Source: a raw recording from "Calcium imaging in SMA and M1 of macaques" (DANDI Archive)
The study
The authors image calcium in projection neurons in deep layers of the supplementary motor area (SMA) or primary motor cortex (M1) of awake rhesus macaques, at rest or reaching to touchscreen targets for reward, using a head-mounted one-photon miniscope and an implanted gradient-index lens.

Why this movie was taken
It is one of many recordings collected to compare activity across areas and conditions. This one is M1 of male macaque U, 4 years old, in a reaching session; reach times are not in the file. GCaMP6f, delivered by AAV mainly to projection neurons, brightens as calcium rises with firing. Left: raw fluorescence, mostly out-of-focus glow. Right: same field, local dF/F above each pixel's 25th percentile in the clip, diffuse background removed, black 0 to white +1.8%; active neurons should be bright spots, fine speckle is noise, and tissue movement can outline vessels or steady spots. The clip lasts 29.8 s, 150 frames 0.2 s apart, each averaging two raw frames, pixels binned 4x4; motion and bleaching uncorrected. Scale not recorded. The excerpt was placed around one randomly chosen event from the authors' table, whose time and position are not given; it may be uneventful.

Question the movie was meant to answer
Which neurons, if any, change in calcium during the reaching session, when, and are any active together or in sequence?

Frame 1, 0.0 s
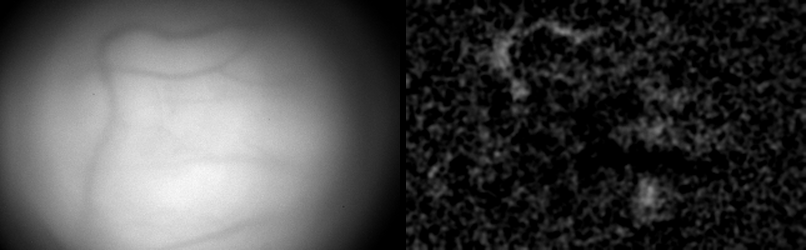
The tissue is deep-layer primary motor cortex, where projection neurons send movement-related output to the spinal cord, brainstem, striatum and other targets. When one of these cells fires, calcium enters through voltage-gated channels and binds GCaMP6f, which brightens within about a hundred milliseconds and fades over several hundred more as calcium is pumped out. Bursts therefore appear as quick rises with slower decays, while single spikes may be lost in the glow of out-of-focus cell bodies, dendrites and axons. Blood vessels cross the field as dark branches because haemoglobin absorbs light. The experiment asks which cells are recruited as the monkey reaches, and whether they fire together or in sequence.

At the start, no widespread population activity stands out. One compact patch between the two lower vessels sits above its own baseline and is the best candidate for an active neuron, though a single frame cannot show whether its calcium is rising or falling. The elongated patches at the upper left follow the bending vessel, and a dark band lies along the middle vessel, so these probably reflect slight brain displacement or a change in vessel calibre or blood volume rather than firing. Most of the remaining tissue is at noise level.

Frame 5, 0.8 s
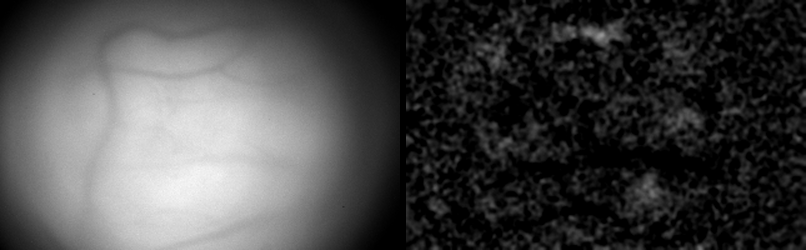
The candidate neuron between the two lower vessels holds its calcium above baseline throughout this interval, with no sharp rise and at most a slight dimming into a more diffuse patch. After one short burst, GCaMP6f would normally have faded substantially in 0.8 s, so the persistence suggests continued firing, overlapping glow from cells or processes out of focus, or a slow baseline shift. The frames cannot separate these.

The other changes look vascular or mechanical. A curved streak beside the middle vessel appears at 0.2 s and is gone by 0.4 s, too thin and brief for a convincing somatic transient. Brightening along the upper vessel moves from segment to segment, ending on its top stretch, as expected if slight pulsation, brain movement or uneven blood-cell content changes local light absorption. A faint patch above the middle vessel at 0.6–0.8 s barely exceeds noise. No second neuron is clearly recruited, so there is no evidence yet of joint or sequential firing.

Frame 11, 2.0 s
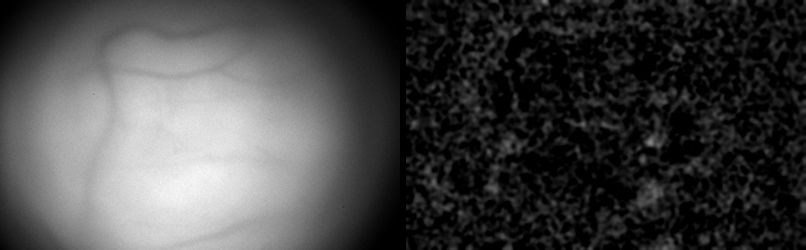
The neuron between the two lower vessels probably fired a brief burst on top of its raised starting level. Its patch sharpens at 1.0 s, is strongest at 1.2–1.4 s, then declines through 1.6 and 1.8 s to a faint remnant at 2.0 s. The rise over some 0.4 s suggests several spikes adding calcium rather than one, and the similarly paced decline fits firing slackening while pumps and exchangers clear calcium and GCaMP6f lets it go. The patch is round, stays in place and does not follow a vessel, which favours a cell; its breadth suggests one lying out of focus. This makes a slow baseline shift less likely.

The streak by the middle vessel returns for single frames at 1.2 and 1.8 s. It lies along a fine dark vessel that slants into the middle vessel, so passing plasma gaps or clustered blood cells explain it better than firing. The upper-vessel brightening and the middle vessel's dark band both fade.

A compact patch just beyond where the two upper vessels converge brightens at 1.0 s and is gone by about 1.4 s. One weak, brief rise is too little to call it a partner cell, and a link to reaching cannot be tested.

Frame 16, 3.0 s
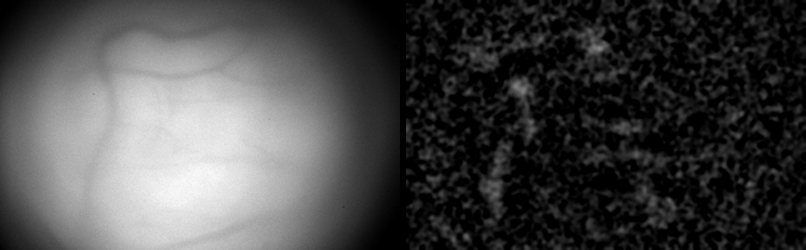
A neuron in the tissue just beneath the upper vessel may have fired weakly at 3.0 s. A compact patch appears there within one 0.2 s step, as GCaMP6f can when a few spikes arrive together, and it sits to one side of the vessel rather than on it. One frame cannot show whether it will fade in place, so this is only a candidate.

The long vessel on the left is probably absorbing less of the background glow. A patch appears beneath its upper branch point at 2.4 s and persists, with some wavering in position and strength, to 3.0 s. Taken alone, it could be a neuron whose calcium has risen. By 3.0 s, however, a tail and a separate streak follow the same vessel. This shared vascular layout favours a change in calibre or blood content, though a cell beneath the branch point cannot be excluded.

The neuron between the two lower vessels shows no new burst. Its faint glow lingers through 2.4 s, nearly vanishes at 2.6 s and returns only as a weak, diffuse patch close to noise, as expected once calcium from the earlier rise has been cleared. No firing sequence is supported.

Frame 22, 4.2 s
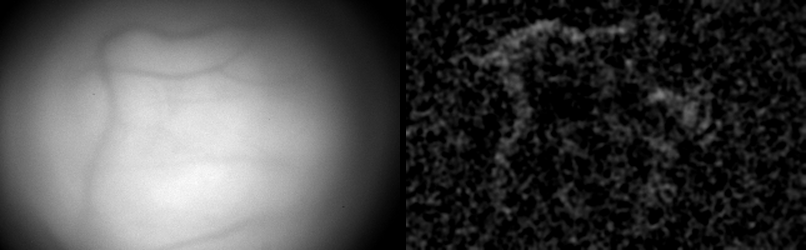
The candidate neuron beneath the upper vessel loses its signal in place, dimming at 3.2 and 3.4 s and gone by about 3.8 s. An abrupt onset at 3.0 s followed by a stationary fade is what a weak, brief burst would leave as calcium is cleared.

The long left vessel is changing how much light it absorbs along most of its length, probably through blood content or calibre. The patch beneath its branch point merges into a continuous band centred on the vessel by 3.4 s. Brightening then spreads up the bend at 3.8–4.0 s and over the upper arch at 4.2 s, weakening the case for a cell there.

A packet of altered blood content travels through a fine vessel that leaves the left one. A short streak advances along this thin dark line, step by step, from 3.2 to 4.2 s, at roughly a third of the field's width per second. A cell body would not move; plasma gaps or clustered red cells, which absorb less or more light as they pass, would.

Ahead of it, a broad patch appears at 3.8 s near where that vessel leads. It could be an active neuron, but the streak is about to reach it, so this is uncertain. The neuron between the lower vessels shows only faint flicker, so joint firing remains unsupported.

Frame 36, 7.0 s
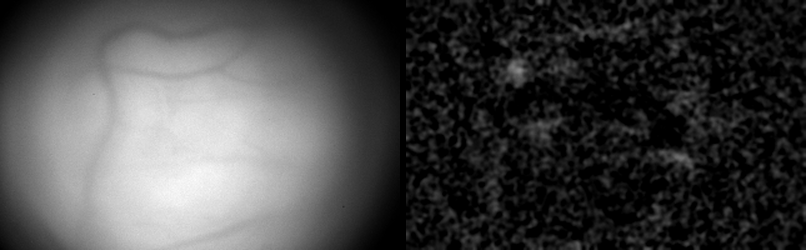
The blood packet in the fine vessel reaches the second candidate neuron's position, so that candidate's peak is probably not a burst. The streak meets the patch at 4.2–4.4 s, the patch is strongest at 4.6 s, its bright core has moved farther along the vessel's course by 4.8 s, and by 5.0 s it is dim. A fixed cell body would fade in place. Still, a broad glow was present before the streak arrived and wavers on to 7.0 s, so weak firing in an out-of-focus cell cannot be excluded.

Vessels explain most other changes. Brightening moves from the upper arch to the lower branch at 5.2 s, then forms a T around their junction with the long left vessel at 6.0 s. The compact patch at that junction at 7.0 s looks like a soma, but its vascular position makes changing calibre or blood content likelier.

Streaks near the middle vessel at 5.2 and 7.0 s lie along the fine vessel slanting into it. At 6.8 s a spot sits at that vessel's upstream end, and by 7.0 s the bright feature is farther toward the middle vessel, as flowing blood would be.

The neuron between the lower vessels shows no clear new burst, so joint firing remains unsupported.

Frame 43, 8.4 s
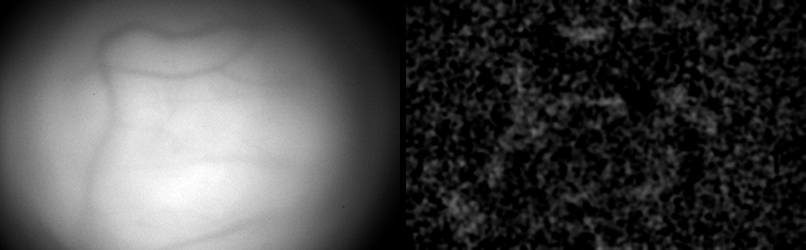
Blood movement dominates this interval. The soma-like patch at the junction on the long left vessel persists through 7.2 s, weakens and stretches along the vessel by 7.6 s, then brightens again at 7.8 s lower down the same vessel. A patch beside the vessel below it becomes distinct, and both dim by 8.2 s. Their shared vascular course still favours changing absorption over firing by two cells.

In the central tissue, a faint bright spot at 8.0 s lies farther from the left vessel at 8.2 s, with a streak behind it by 8.4 s. It sits on the fine vessel that carried the earlier packet, so another passage is likely, though it is close to noise.

Spots near the middle vessel repeat a course. One sits at the upstream end of the slanting fine vessel at 7.4 s and lies farther along it at 7.6 s; another does the same at 7.8 and 8.0 s. Blood flowing into the middle vessel explains this better than cells.

A neuronal candidate appears beyond the lower end of the left vessel, clear at 8.0–8.2 s and more diffuse by 8.4 s. This could be a short calcium rise in an out-of-focus cell, but it lies toward the dim lens edge, where small optical changes matter more. The neuron between the lower vessels shows no clear burst, so joint firing is unsupported.

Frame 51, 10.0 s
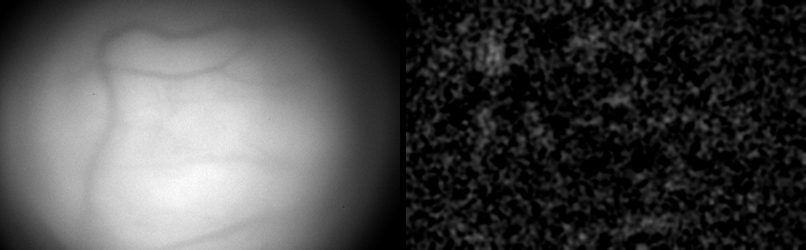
A small pocket of altered blood content probably travels through a fine vessel again in this interval. A patch beside the long left vessel at 9.0–9.2 s is followed at 9.4 s by one just inward of it, with an arm pointing into the central tissue. A streak lies further along that line at 9.8 s, and its brightest part is further still at 10.0 s. The course resembles the one traced at 3.4–4.2 s, and a recurring outward path suits plasma gaps or uneven blood cells better than cell bodies, which stay put. Neurons firing in sequence could look similar, but the streaked, moving shape argues against it.

A patch outside the upper bend wavers from 9.0 s and becomes more compact by 9.8–10.0 s. A neuron is possible, but the vessel beside it has brightened repeatedly.

The candidate beyond the left vessel's lower end fades by 8.6 s. Later glow there is streaked and displaced, weakening my neuronal reading. No joint firing is evident.

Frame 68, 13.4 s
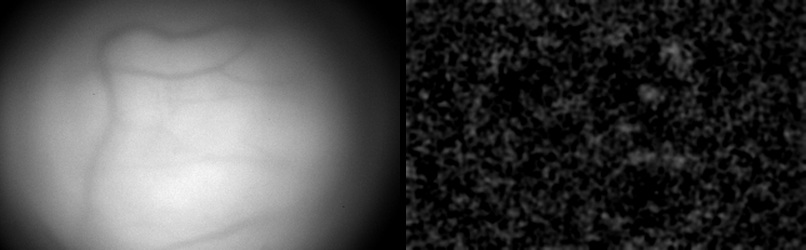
The middle vessel probably takes in more blood or widens, absorbing more light. It darkens by 10.2 s and stays dark to about 12 s, and the change is centred on the vessel, as a change in calibre or blood content would be; a sideways shift would brighten one edge and darken the other.

A packet meanwhile runs down the fine vessel slanting into it. A compact spot at its upstream end at 10.4 s becomes, by 10.6 s, a bright streak farther along, the strongest signal in several seconds, and is nearly gone at 10.8 s. At 10.8 s the earlier packet also brightens the far end of the fine vessel from the left vessel, where the second candidate neuron had appeared, further weakening that candidate. The patch outside the upper bend fades by 11.6 s, and the tissue is then nearly quiet.

A better neuronal candidate appears just beyond where the two upper vessels converge, the site that flared at 1.0 s. Its patch is absent at 12.2 s, strongest at 12.6 s and in the same place, dimmer, to 13.4 s, as slowly clearing calcium would look. A smaller, rounder patch between it and the middle vessel appears only at 13.4 s. These could be two cells in succession, but the middle vessel also brightens then, so a firing sequence remains unproven.

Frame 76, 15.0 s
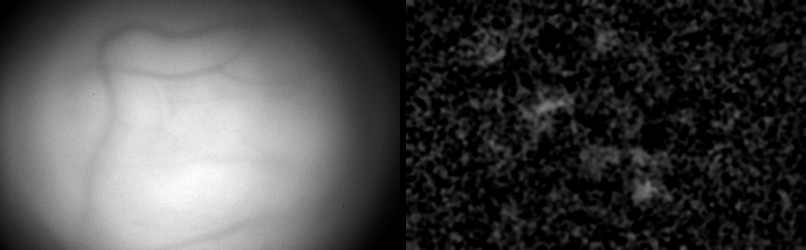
Changing blood content or calibre in the middle vessel probably dominates this interval. A bright band along it persists from 13.4 to 14.8 s, then breaks into diffuse patches at 15.0 s. The brightening is centred on the vessel, so the vessel is absorbing less light, as when it narrows or carries fewer red cells; a tissue shift would favour one edge. The darker tissue beside it is largely produced by background removal around a bright line.

A packet again leaves the long left vessel: a faint patch beside it at 14.4 s, a brighter one farther along at 14.8 s, and an oblique streak farther inward at 15.0 s. This repeats the course and pace of earlier passages, strengthening the case for plasma gaps or uneven blood cells in a fine vessel.

The smaller patch from 13.4 s is gone by 13.6 s. The one beyond the upper vessels flickers back at 13.8 s and is lost by 14.2 s, so a sequence is not supported. At 15.0 s a compact patch appears between the two lower vessels, near the first candidate neuron. Renewed firing is possible, because its abrupt rise lies away from the vessel, but one frame so close to the dissolving band is weak evidence.

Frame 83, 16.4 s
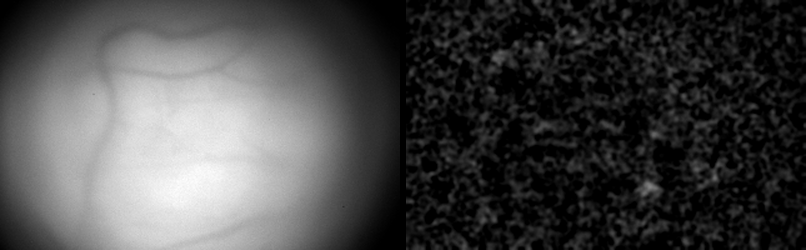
The neuron between the two lower vessels probably raises its calcium again. Its patch from 15.0 s becomes diffuse by 15.2–15.4 s and nearly disappears at 15.6 s, then returns in nearly the same place at 16.0 s and is compact by 16.4 s. That return after the middle-vessel band has broken up and faded makes vessel movement a weaker explanation than before, though the rise is small and the earlier patch faded quickly for GCaMP6f.

The central streak from 15.0 s sits farther from the left vessel at 15.2 s and farther still at 15.4 s, then is gone by 15.6 s. A fast, continuous outward passage again suits uneven blood cells or plasma in a fine vessel.

A second bright spot near the neuron could look like a partner, but from 16.0 to 16.4 s it appears to shift steadily outward and become fainter and more diffuse. It is more likely another moving blood feature than a cell, so joint firing remains unsupported.

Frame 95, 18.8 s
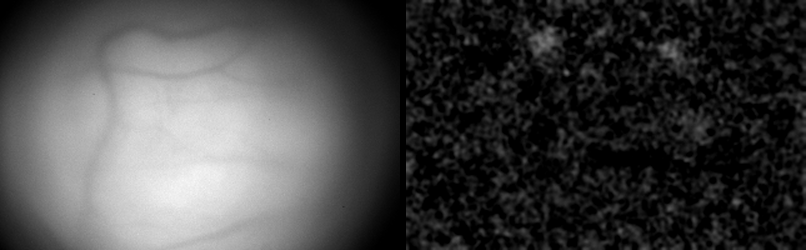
Two groups of neurons or processes may be raising their calcium together, the best hint of joint activity so far. One patch lies in the tissue enclosed by the two upper vessels. It is faint and broad at 16.8–17.2 s, wavers, then strengthens and becomes compact by 18.8 s. The other sits just beyond where those vessels converge, about where the 12.8–13.4 s candidate appeared. It is diffuse at 17.2 s, weak at 18.0 s and compact again by 18.8 s, and its return makes an active cell there somewhat more plausible.

However, the middle vessel darkens at 18.4–18.8 s, with diffuse glow above it, so a shared shift in tissue position or blood volume could produce all these changes. The slow, uneven build-up also suits that explanation, or sustained firing in out-of-focus cells, better than one sharp burst.

The neuron between the lower vessels is near noise by 16.8 s, a quick loss for GCaMP6f that weakens my renewed-firing reading.

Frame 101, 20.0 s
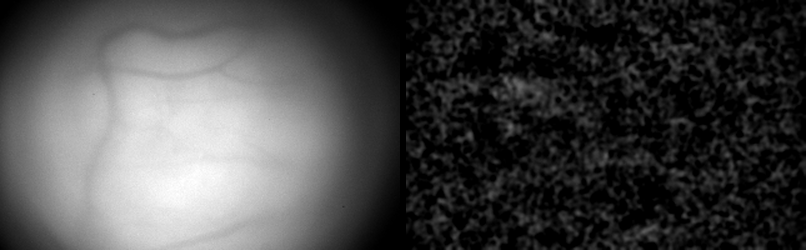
The cell or cells in the tissue enclosed by the two upper vessels are probably losing calcium after a modest rise. Their patch is broad and still strong at 19.0 s, dims in roughly the same place through 19.2–19.4 s, and is only a wavering remnant by 19.6–20.0 s. That gradual loss suits slackening firing and GCaMP6f decay, though a change lasting seconds could also come from blood volume in the vessels on either side.

The supposed partner beyond the vessels' convergence declines over much the same second. Its patch smears into a diffuse trail at 19.0 s and has lost its shape by 19.2 s, but a weak average glow remains, so the two fall together rather than apart. A shared slow rise and fall keeps joint activity possible. It is equally what a common blood-volume change would give, because blood absorbs both excitation and emitted light, and the middle vessel's dark band also largely lifts at 19.0 s.

A new patch forms on the long left vessel just below its junction, following faint glow along the vessel at 19.6 s. It is clear at 19.8 s and extends into the central tissue by 20.0 s, so altered blood content is likelier than a neuron firing next in sequence.

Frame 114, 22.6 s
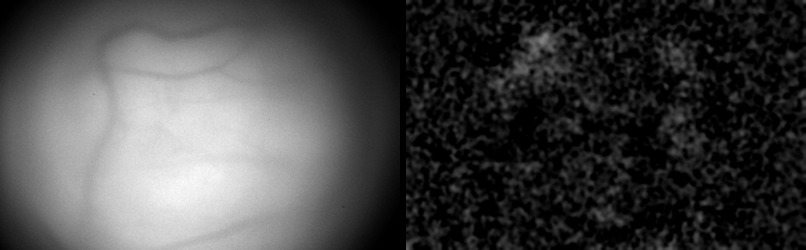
The patch on the long left vessel just below its junction follows a partly neuron-like course. It is compact and strongest at 20.4 s, dimmer in the same place at 20.8 s, and only a faint remnant by 21.2–21.8 s, as GCaMP6f would do after a brief burst. A cell under the vessel is therefore possible. Yet the patch is centred on the vessel itself, at the place where the vessel-wide brightening of 3.0–3.4 s was strongest, so a local change in calibre or blood content would look much the same.

The middle vessel brightens at the same time and by 21.2 s forms a thin line that is largely gone by 21.8 s. This brightening is centred on the vessel, which favours reduced absorption over a sideways tissue shift. Two vessels changing together leaves a vascular cause for the patch open.

By 22.2–22.6 s, the tissue enclosed by the two upper vessels brightens again, while fainter patches appear beyond their convergence, repeating the pairing near 18.8 s. Recurrence allows joint firing, but the glow is broad, builds slowly and spills across the left vessel, so a change in blood volume remains at least as likely.

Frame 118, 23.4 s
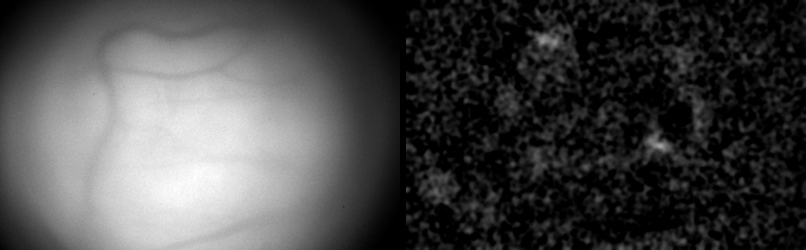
A packet of altered blood content probably enters the fine vessel that slants into the middle vessel at 23.4 s. Its compact patch is the sharpest signal of the interval, with no comparable spot there at 23.2 s. A burst could raise GCaMP6f within 0.2 s, so the spot resembles a firing neuron. It lies, however, on the same fine vessel where streaks appeared and moved on within a frame at 1.2, 7.8 and 10.4–10.6 s, so flow is the likelier cause. Whether it stays put and decays gradually should separate the two.

The tissue enclosed by the two upper vessels stays above baseline throughout, unlike these brief flickers. Its glow concentrates beneath the upper vessel by 23.2–23.4 s, while the extension across the left vessel weakens. Sustained firing by an out-of-focus cell is therefore somewhat more plausible, though slow changes in the bordering vessels could also brighten that tissue. The patches beyond the vessels' convergence stay weakly raised as well, so the slow pairing persists without showing which cause is right. No joint or sequential firing is established.

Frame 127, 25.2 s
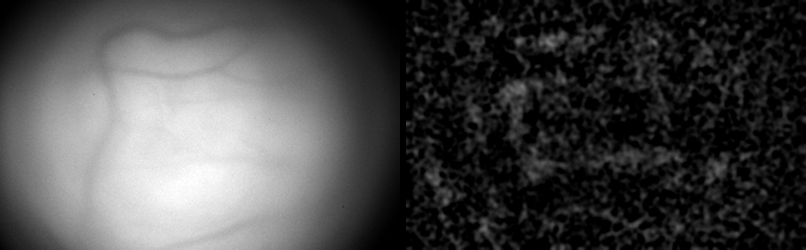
The tissue just beneath the upper vessel now holds the steadiest neuronal candidate in the clip so far. Its patch stays compact in nearly the same place from 23.4 to 24.8 s while features elsewhere move, then dims and spreads along the vessel by 25.2 s. Continued firing that keeps calcium raised, followed by clearance, would produce this course, although the vessel beside it and the streaked ending leave altered absorption possible.

Blood runs repeatedly down the fine vessel slanting into the middle one. The patch of 23.4 s has moved on toward the middle vessel by 23.6 s. A fresh spot is back at the upstream end at 23.8 s and is in turn farther along at 24.0 s, and another follows a similar course near 24.6–24.8 s. Successive packets on one path, each gone from its starting point within 0.2 s, exclude a fixed firing cell. The band along the middle vessel from 24.0 s is centred on that vessel and probably reflects reduced absorption.

An elongated patch near the lens edge, outside the left vessel, brightens from 23.4 s, is clearest at 24.0 s and lingers; its shape does not suggest one soma. The patch reappearing below the left vessel's junction at 25.2 s trails along that vessel, so joint firing remains unsupported.

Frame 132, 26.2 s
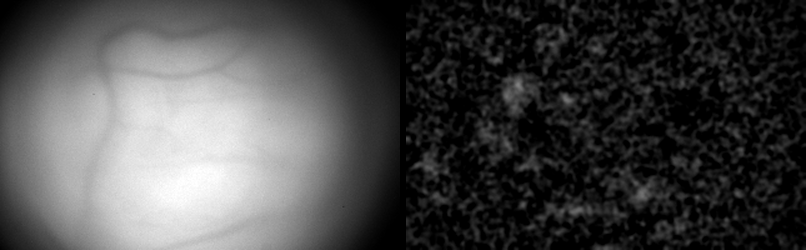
A small neuron in the tissue beneath the upper vessel probably fires weakly. A compact spot appears at 25.4 s, is clearest at 25.6 s, fades at 25.8 s and is gone by 26.0 s. It lies well along the tissue strip from the 23.4–24.8 s candidate, which breaks up at the same time, and matches the place of the brief 3.0 s rise, so the same cell may be active again.

The patch on the long left vessel, just below its junction, is the strongest signal of the interval. It becomes round by 25.4 s, tightens at 25.6 s and dims in place by 25.8 s, a course several spikes and calcium clearance could produce. It broadens and brightens again by 26.2 s. Repeated activity in one place supports a cell, but the patch is centred on the vessel and about twice as wide as the small spot, so an out-of-focus cell beneath the vessel and a local change in blood absorption both remain possible.

The band along the middle vessel disappears as this patch dims at 25.8 s, yet the patch returns without it, so the two need not share a cause. A patch between the two lower vessels at 26.2 s, near the first candidate neuron, is too new to establish joint firing.

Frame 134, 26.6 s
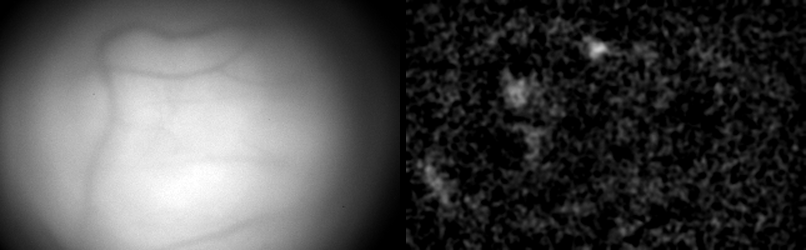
A neuron in the tissue just beneath the upper vessel fires a brisk burst at 26.4 s, the clearest candidate event so far. Its compact patch is absent at 26.2 s, abruptly becomes the brightest signal of the interval, and stays in nearly the same place, slightly dimmer and less round, at 26.6 s. A rise within one 0.2 s step followed by slower loss is what GCaMP6f would show after several spikes. It coincides with the weak spot of 25.4–25.6 s and the brief rise at 3.0 s, and is nearly three times as strong as the former, so one cell has probably fired again, harder. It is not the steady 23.4–24.8 s candidate, which lay about three patch widths away.

The patch below the left vessel's junction is already raised before this burst, peaks modestly at 26.4 s and remains bright at 26.6 s. The two therefore overlap, a hint of joint activity, but the second is broader and centred on a vessel, and an elongated patch near the lens edge strengthens alongside, so a vascular change could contribute.

The patch between the two lower vessels fades by 26.6 s without developing into a burst. A new streak inward of the left vessel suits a fine vessel better than a soma.

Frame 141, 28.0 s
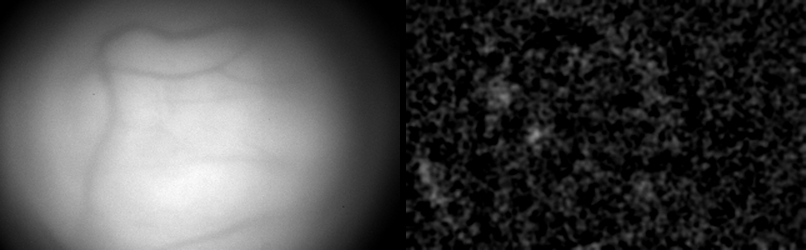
The neuron beneath the upper vessel now completes the most convincing calcium transient of the clip. After its abrupt rise at 26.4 s, its patch stays in place and dims step by step through 26.8 and 27.0 s to a faint spot at 27.2 s, and is lost in noise by 27.6 s. Fast onset and slower, stationary decay are what GCaMP6f shows as firing stops and calcium is cleared.

The candidate below the left vessel's junction fades over much the same period, but less cleanly: at 26.8 s its glow spreads inward towards the streak. The elongated patch outside the left vessel persists to 28.0 s, so its movement or blood change does not simply track the upper cell's decay. Overlapping activity remains possible, but one coincidence cannot establish coordination.

Inward of the left vessel, a diffuse patch at 27.2 s stays nearly in place and sharpens by 28.0 s. This could be a cell raising its calcium, so my fine-vessel reading at 26.6 s was too firm.

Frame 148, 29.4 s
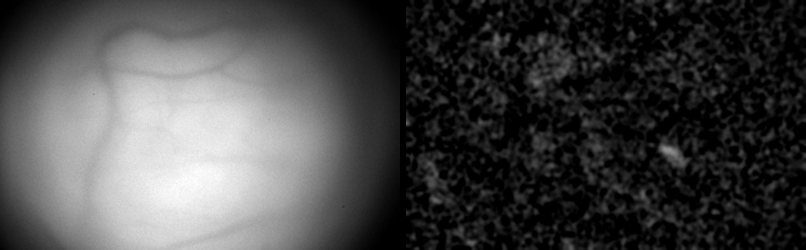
Blood moving through the fine vessel that slants into the middle vessel probably causes the strongest signal of this interval. A compact patch at 29.2 s looks like a soma whose calcium has risen, but by 29.4 s the brightest spot is farther along that vessel and nearer the middle one, stretched into an oblique streak. A fixed cell body would not shift this way, and the course repeats the passages of 23.4–24.0 s.

The cell proposed inward of the left vessel dims by 28.2 s and leaves only a wavering, displaced glow, so the case for its calcium rising is weaker. A compact patch near the left vessel at 28.4–29.0 s is not a return of the one below the junction: it lies on the vessel's outer side, about a cell's width away, as it already did at 28.0 s. It is lost by 29.2 s. Weak firing by another cell is possible, but a change at the vessel's edge would look alike.

The site between the two lower vessels glows faintly at 28.2 and 28.6 s, too weakly to call a burst. A broad, faint glow in the tissue enclosed by the two upper vessels at 29.4 s could be out-of-focus activity or blood volume. It is not a repeat of the sharp 26.4 s burst, which remains the best neuronal event, and no joint or sequential firing is established.

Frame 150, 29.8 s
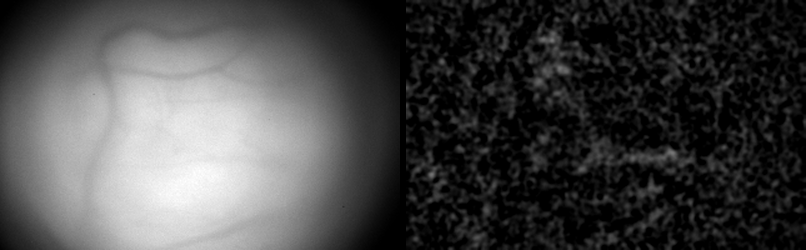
Blood movement still dominates as the clip ends. The streak from the slanting fine vessel has reached the middle vessel's line by 29.6 s, dims to a loose patch, and is gone by 29.8 s. This supports the moving-feature reading over a firing soma, whose glow would fade in place. A continuous bright band then lies along the middle vessel at 29.8 s, as in earlier episodes, so that vessel is probably absorbing less light again through a change in calibre or blood content.

The glow in the tissue enclosed by the upper vessels persists but breaks into uneven spots, some spilling past the lower of them, so sustained out-of-focus firing is possible but unproven. A faint patch between the two lower vessels, near the first candidate neuron, wavers close to noise.

The 26.4 s burst therefore remains the best evidence of a firing neuron. Neither coordinated nor sequential activity is established, and without reach times no link to movement can be drawn.

